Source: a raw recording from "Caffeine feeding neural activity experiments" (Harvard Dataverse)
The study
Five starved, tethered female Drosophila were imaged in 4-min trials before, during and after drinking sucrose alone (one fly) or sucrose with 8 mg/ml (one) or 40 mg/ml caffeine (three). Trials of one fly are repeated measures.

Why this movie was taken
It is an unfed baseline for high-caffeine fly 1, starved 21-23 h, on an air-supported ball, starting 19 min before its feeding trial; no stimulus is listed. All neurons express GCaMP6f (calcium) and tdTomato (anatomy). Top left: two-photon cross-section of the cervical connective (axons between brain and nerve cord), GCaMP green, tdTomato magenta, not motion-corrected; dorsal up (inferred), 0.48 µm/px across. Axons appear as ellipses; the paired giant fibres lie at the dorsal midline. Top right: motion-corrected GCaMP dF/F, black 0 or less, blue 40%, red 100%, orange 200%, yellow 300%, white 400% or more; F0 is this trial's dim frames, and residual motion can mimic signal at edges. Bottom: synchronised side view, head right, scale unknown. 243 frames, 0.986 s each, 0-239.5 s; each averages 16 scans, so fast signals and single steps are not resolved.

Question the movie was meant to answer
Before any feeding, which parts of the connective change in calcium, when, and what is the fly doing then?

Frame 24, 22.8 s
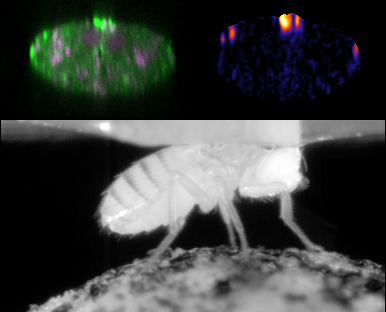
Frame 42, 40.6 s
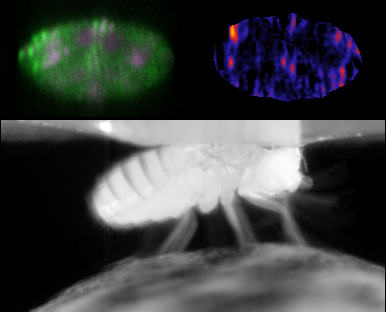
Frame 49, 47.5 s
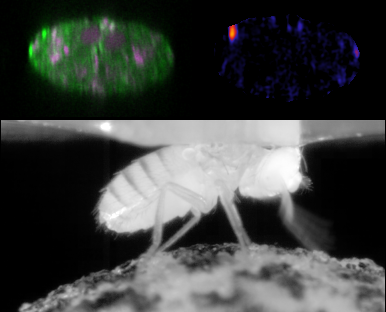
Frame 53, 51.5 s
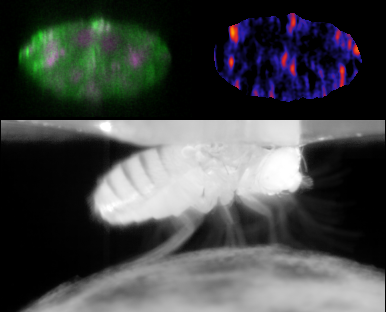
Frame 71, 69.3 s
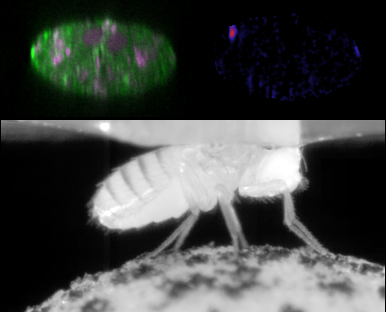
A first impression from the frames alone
A dorsal pair surges around some stops and not others. Frames: the pair jumps to about 200-280% dF/F in the last blurred second of walking (19.8 s) and reaches about 400% once the fly stands (21.8-22.8 s). It surges again at 84-85 s and 149-152 s, while most other axons are at or near baseline. Raw profiles brighten and the section is steady. Stops at 45.5, 105.9, 163.3 and 199.9 s bring little or no surge. The stronger member stays raised for about 5 s after the ball stops, longer than GCaMP6f decay explains. Inference: firing is gated by something beyond stepping, such as a stopping command, settling or arousal.

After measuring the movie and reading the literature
Dorsal axon pair surges at some halts
In two recordings of one fly, a pair of nerve fibres at the top of the neck connective brightened strongly at 7 of 30 halts and little at 18, resembling resting and halting neurons already described; what triggers it was not found.

What gates this signal was not found, and everything firm comes from one fly. With that said, the observation is real. As this unfed fly halts, most neck axons dim, but a pair at the dorsal midline above the giant fibres sometimes surges. In the main movie 3 of 14 stops carry a large surge; with a second trial of the same fly, 7 of 30 do and 18 stay below 30% dF/F. The stronger member climbs from 0.01 to 3.49 over frames 19-23, and reaches 2.04 at frame 86 and 3.15 at frame 152.

It is unlikely to be an artefact of movement or processing. Uncorrected GCaMP rises 3.9-5.2x in sharp, still frames, against 1.5-1.7x for displayed tdTomato. That smaller rise is unexplained; bleed-through is a guess. A midline axon between the two members is active in walking instead, and contaminates the weaker member. One-second averaging and clipping at 400% blur onset and flatten peaks.

The link to stopping is modest. Twelve of 22 onsets fall within two frames of a stop, against 6.5 by circular shift (p about 0.01), but a stricter stillness threshold gives p 0.10-0.18, and neither trial alone reaches 0.05. In the main movie, onsets are no commoner in still frames than chance (5 of 11, p 0.56); in trial 003 they are (7 of 11, p 0.01). Surge 1 begins in the last moving second and surge 3 two seconds after the ball stops; others occur mid-stand or mid-walk. So a stop command is unsupported. That something besides stepping matters is supported, while settling and arousal are untested.

Other correlates remain open. A foreleg moves or is raised around surges 1 and 3 and in one surge of trial 003; grooming and ball force were not scored. The abdomen extends in surge 2 only. Proboscis position does not correlate. Halving takes two to three frames here against about one in trial 003, suggesting 2-3 s of continued firing, not five.

Other flies add little: 0 of 4 show a clear repeat. The sucrose fly has a candidate (1 of 13 stops), low-caffeine fly 1 has 1 of 4, fly 3 has no testable stops and fly 2 was not traced.

The passages read in the source do not plot this, though Fig. 4d,f captions describe non-locomotor averages. The nearest result is rest-encoding descending neurons close to the giant fibres and at the lateral edges, where a companion axon also rises here. BRK ascending neurons are likewise recruited in a subset of halts. My reading, about 50%: a new example of such axons, identity and direction unknown.

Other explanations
1. Foreleg posture, grooming or ball pushing: about 20%, not excluded. For: a foreleg moves in frames 22-24, forelegs are raised just before surge 3, and held out during the surge at frames 17-18 of trial 003; BRK neurons behave so. Against: prolonged foreleg waving at frames 139-147 brings little (L at most 0.35). Grooming was not scored; ball force unmeasured.
2. Chance alignment of spontaneous events with stops: about 15%, given the threshold sensitivity.
3. Abdominal or visceral event, or arousal: about 10%. For: abdomen extension and blob in surge 2 (1 of 3). Against: none seen in surges 1 and 3.
4. Specific stop command: about 5%. Against: 23 of 30 stops lack a large surge; surge 3 and trial 003 frame 192 start about 2 s late.
5. Proboscis extension: about 5%. For: coincides at trial 003 frame 44 and sucrose fly frames 17 and 133. Against: r -0.02, -0.14, -0.04 in still frames (crude brightness proxy); extensions at frames 4-6, 124-126 and 167 have no surge.
6. Artefact of motion, registration, focus or averaging: about 3%. One-second averaging, F0 taken from this trial, the mask edge and clipping change size and timing, but the uncorrected raw panel shows the rise in sharp, still frames. For: displayed tdTomato rises 1.5-1.7x and follows GCaMP in L (r 0.82), but weakly in R (r 0.17), so bleed-through is a guess. A 4-5x GCaMP rise is not explained by it.

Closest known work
Nearest: PMC9605690 (Aymanns et al. 2022, passages opened). Same lab and view. Rest-encoding descending neurons lie medially, close to the giant fibres, and at the lateral extremities, at less consistent positions across animals. Same: site, lateral-edge companion, activity at rest. Differs: passages report rest encoding overall; here axons may be ascending.
PMC11446846 (Sapkal et al. 2024, passages opened): BRK ascending neurons are recruited only in a subset of halts, matching grooming or ball pushing. Same: selective recruitment. Differs: identified axons; here identity unknown, grooming unscored.
PMC10076225 (Chen et al. 2023, passages opened): ascending neurons encoding rest and proboscis extension; sparse lines.
PMC9411199 (source, passages opened): dorsomedial onset of caffeine waves, a different event.
PMC6135764 (abstract only): DNp09 freezing to looming; no stimulus listed here.
Left as new: only the surge-by-surge record of this pair against stops in one fly.

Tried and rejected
- Stop-locked command: rejected; 7 of 30 stops, variable lag.
- Proboscis as sole driver: no correlation in still frames.
- Length of preceding movement or following stand as predictor: no pattern by eye over 30 stops; no formal test.
- Motion artefact: rejected by the raw GCaMP rise and the opposite behaviour of axon C.
- Homologous pair in other flies: not established, 0 of 4 clear.
- Grooming, ball force, identity: not tested.
- Search for pause-active connective neurons returned nothing closer.

